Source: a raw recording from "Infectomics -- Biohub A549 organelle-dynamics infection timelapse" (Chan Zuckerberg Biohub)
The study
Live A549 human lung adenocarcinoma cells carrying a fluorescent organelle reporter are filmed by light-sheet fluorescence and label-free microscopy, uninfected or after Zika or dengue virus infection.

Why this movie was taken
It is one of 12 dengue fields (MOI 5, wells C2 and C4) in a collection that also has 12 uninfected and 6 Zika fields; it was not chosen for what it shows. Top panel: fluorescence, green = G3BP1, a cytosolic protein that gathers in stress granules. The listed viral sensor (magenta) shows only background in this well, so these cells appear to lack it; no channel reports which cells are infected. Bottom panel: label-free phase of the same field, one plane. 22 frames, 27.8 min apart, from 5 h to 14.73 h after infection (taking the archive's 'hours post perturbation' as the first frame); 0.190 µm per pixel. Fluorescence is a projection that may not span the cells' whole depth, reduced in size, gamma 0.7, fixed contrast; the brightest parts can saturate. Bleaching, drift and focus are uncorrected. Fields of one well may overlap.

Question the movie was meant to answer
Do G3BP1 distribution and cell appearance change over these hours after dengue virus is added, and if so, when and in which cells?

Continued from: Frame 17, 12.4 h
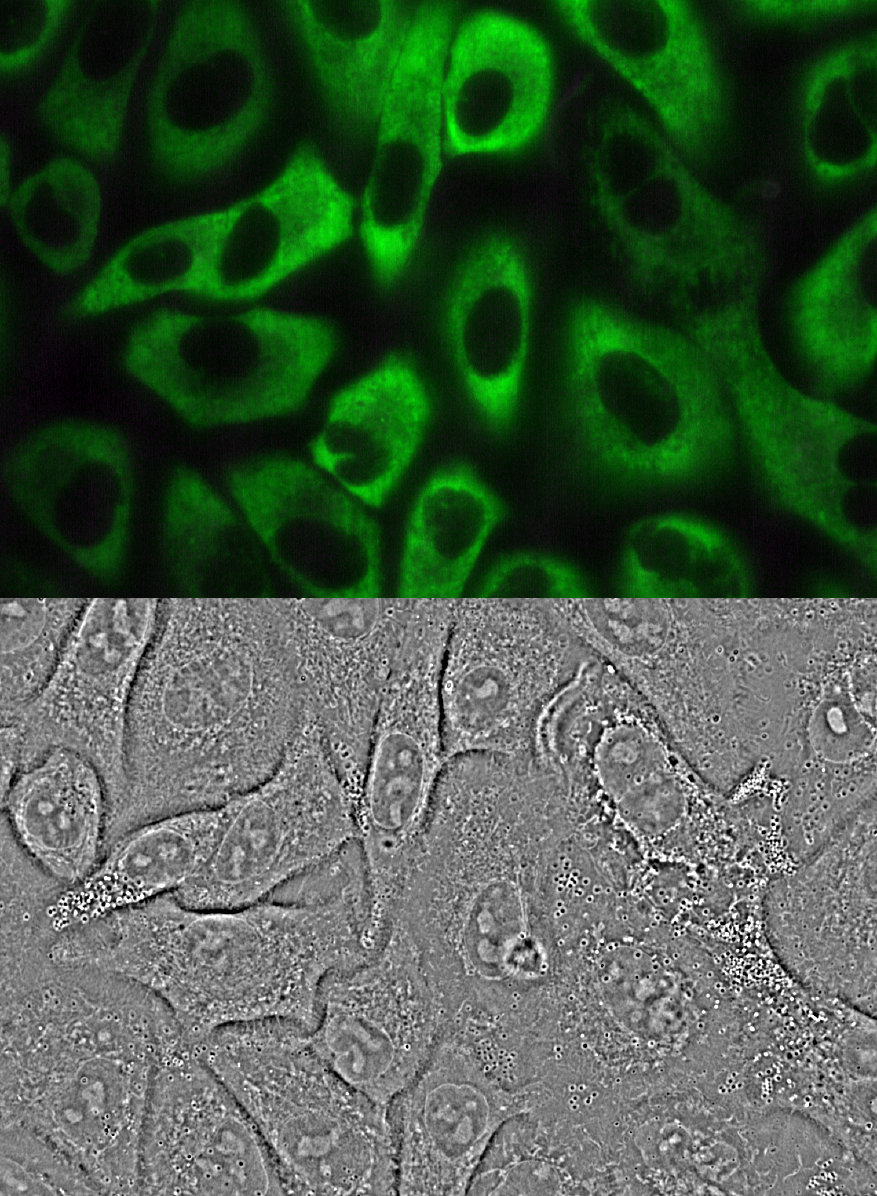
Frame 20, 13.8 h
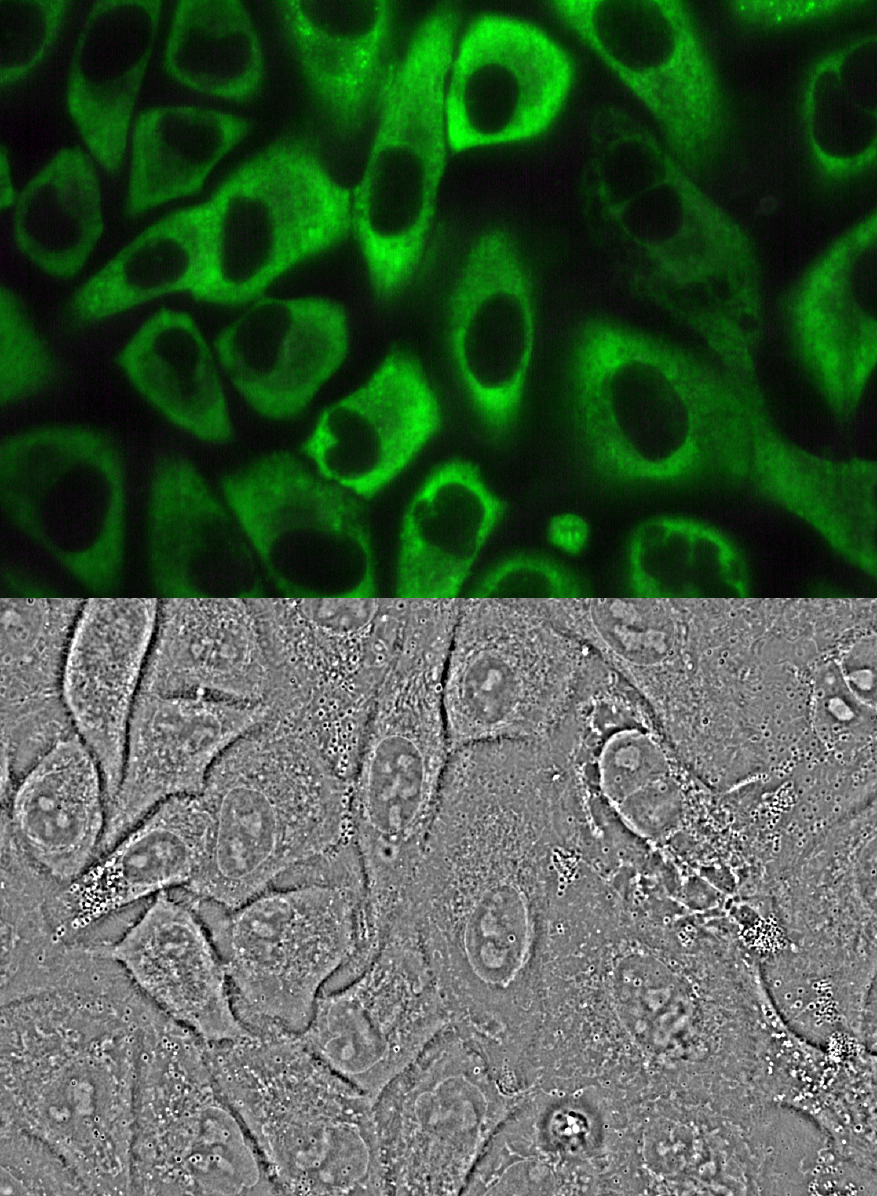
Two cells complete mitosis, and two others begin to gather G3BP1 into foci. By 12.9 h the broad cell above the bright pair and the polygonal cell below it have rounded on retraction fibres. G3BP1 fills both, as expected after nuclear envelope breakdown, and the upper cell shows a narrow G3BP1-poor bar, presumably its metaphase chromosomes. At 13.3 h the upper cell has separated and its daughters are regaining dark nuclei, while the lower pair still blebs. By 13.8 h all four daughters have spread and exclude G3BP1 from their nuclei. Division therefore continues, though neither cell's infection status is known.

In a cell at the upper field edge, many small cytoplasmic G3BP1 foci appear by 12.9 h and persist to 13.8 h, when brighter ones appear in a second edge cell. These are candidate early stress granules confined to a minority. Other cells show no matching step, so focus alone is an unlikely cause.

The old remnant slips off its neighbour's nucleus by 13.3 h and is gone from that cell by 13.8 h, which favours surface attachment over engulfment. A round, G3BP1-positive body appearing elsewhere is probably a different dying fragment, since the remnant had lost its signal. The dim binucleate cell's G3BP1-poor space is divided into several outlined compartments at 12.9 h, and these keep changing shape.

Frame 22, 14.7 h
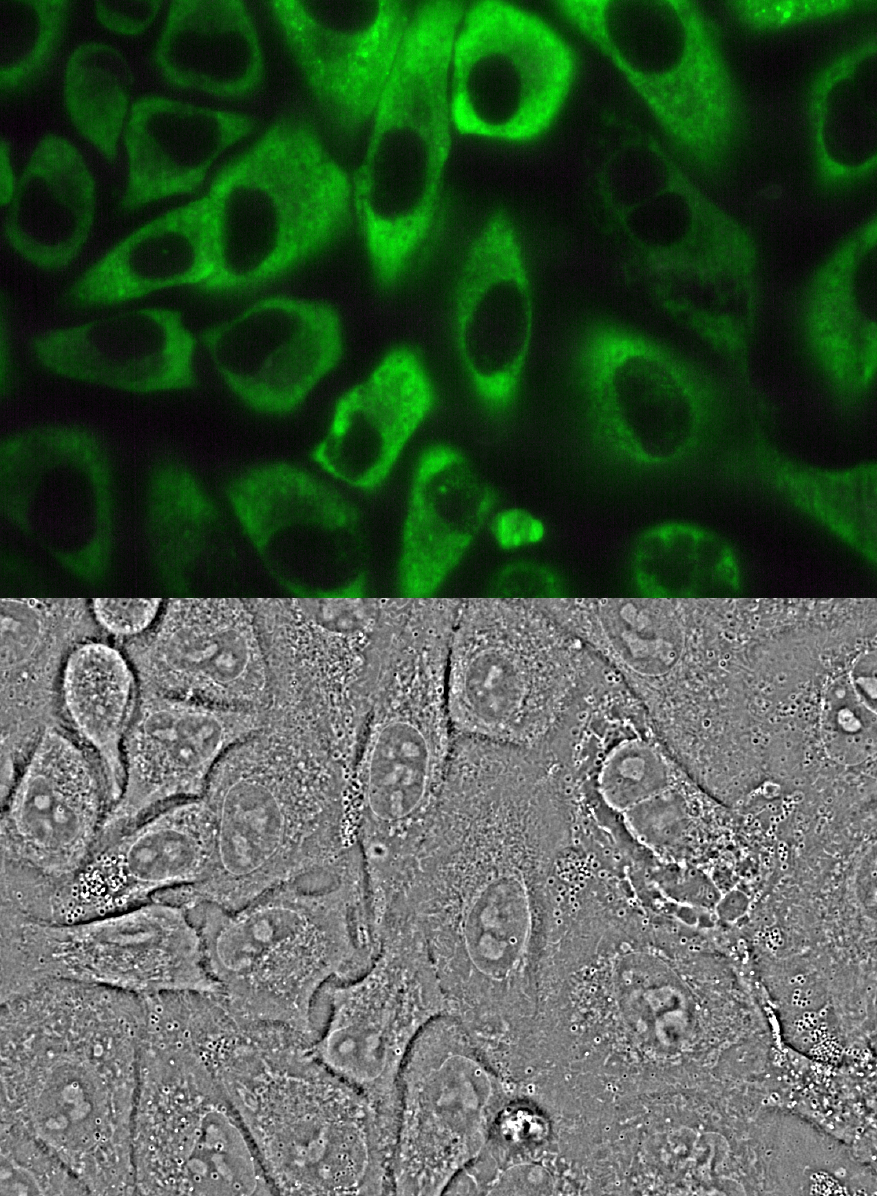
The cells are still cycling, and the candidate granules have not become a broad stress response. The elongated cell near the upper edge has rounded by 14.3 h, with G3BP1 throughout except for a narrow bar, presumably the metaphase chromosomes. By 14.7 h two smaller bodies replace it, each with a G3BP1-poor nucleus, one a teardrop with a trailing tail; another mitosis has thus run from metaphase to re-forming nuclei within about 28 minutes. Of the lower daughters from the earlier division, one elongates and crawls away from its sister.

The upper-edge foci persist at 14.3 h but are less distinct by 14.7 h, while the second edge cell stays brightly speckled. The angular cell's lower neighbour shows a few specks within a G3BP1 haze over its nucleus, as it did at 10.1 to 10.6 h; other nuclei also blur, so this is probably cytoplasm seen above the nucleus and not a new response. The G3BP1-positive dying body swells into lobes against that cell, without visible uptake.

The dim binucleate cell now holds a chain of outlined, G3BP1-poor compartments beside its nuclei, a rearrangement of those present earlier. They may be vacuoles or gaps between thin processes.

Through 14.7 h, G3BP1 redistribution is thus confined to a few cells, of unknown infection status.

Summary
These A549 cells keep G3BP1 dissolved in the cytoplasm and out of the nucleus. In other work, stalled translation releases mRNA with which G3BP1 condenses into stress granules. From 5 to about 12.4 h the protein stayed essentially diffuse, with only sparse puncta from 9.6 h that neither grew nor multiplied. From 12.9 h, foci appeared in one upper-edge cell, and by 13.8 h brighter ones appeared in a second.

The cells kept cycling. One divided at 5.0–5.9 h, two more at 12.9–13.8 h and another at 14.3–14.7 h; G3BP1 filled each cell at mitosis and left the nuclei again as daughters re-formed them. Between divisions, cells retracted tails, extended fronts and reversibly deformed their nuclei, probably through actomyosin and adhesion turnover.

One vacuolated body fragmented, lost its G3BP1 by 7.8 h and left a remnant that moved over a neighbour and was gone by 13.8 h; a second dying body appeared by 13.8 h and became lobed by 14.7 h. The dim binucleate cell developed G3BP1-poor holes by 11.0 h and outlined compartments by 11.9 h, which kept rearranging.

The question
The movie answers this partly. Most cells show no lasting change in G3BP1 distribution, as the 5.0, 9.6 and 12.4 h frames show. Candidate stress granules appear from 12.9 h in one upper-edge cell, fading by 14.7 h, and from 13.8 h in another, which stays speckled. Other cells show no matching step, so focus alone is an unlikely cause. Two other fields of this dengue well each contain a cell with clear foci, one from about 11.5 to 12.9 h before dispersing and one at 13.3 and 14.7 h. In three uninfected fields most cells stay diffuse, but one has bead-like specks late, so puncta alone do not prove infection. Automated counts of puncta did not separate the fields.

Appearance changes mainly through division, motility, two dying bodies and the binucleate cell's compartments. Uninfected cells also divide. Without an infection marker none of this can be assigned to dengue. Scarce granules do not show normal translation either: dengue represses host translation in hepatoma and A549 cells, and the infected hepatoma cells formed no detectable granules [PMC5225315]. Suppression, no stress or no infection would each fit.

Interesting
1. The dim binucleate cell forms G3BP1-poor compartments, one about 20 µm long at 11.9 h and a chain of smaller ones by 14.7 h. They could be vacuoles or gaps between thin cell processes. The structures are clear, the cause is not. Fluid-phase dextran, a membrane dye and later dengue NS3 or dsRNA staining would separate these.

2. The angular cell and its lower neighbour, sisters from the first division, repeatedly lobe and smooth their nuclei (9.6, 12.4 h). Soft post-mitotic envelopes or cytoskeletal pushing could do this. I am confident of the shape changes, less so of the cause. Lamin imaging and myosin or microtubule inhibitors would test it.

3. G3BP1 foci arise late, in single cells, while neighbours stay diffuse, and can fade within hours. This could be brief, cell-by-cell stress-granule assembly, as reported for sporadic oscillating granules in dengue-infected hepatoma cells (cited in PMC5225315), but it could also be unrelated to virus. Confidence is moderate that the foci are real, low on their cause. A second granule marker such as eIF3B, with NS3 or dsRNA staining of the same cells and shorter frame intervals, would test it.

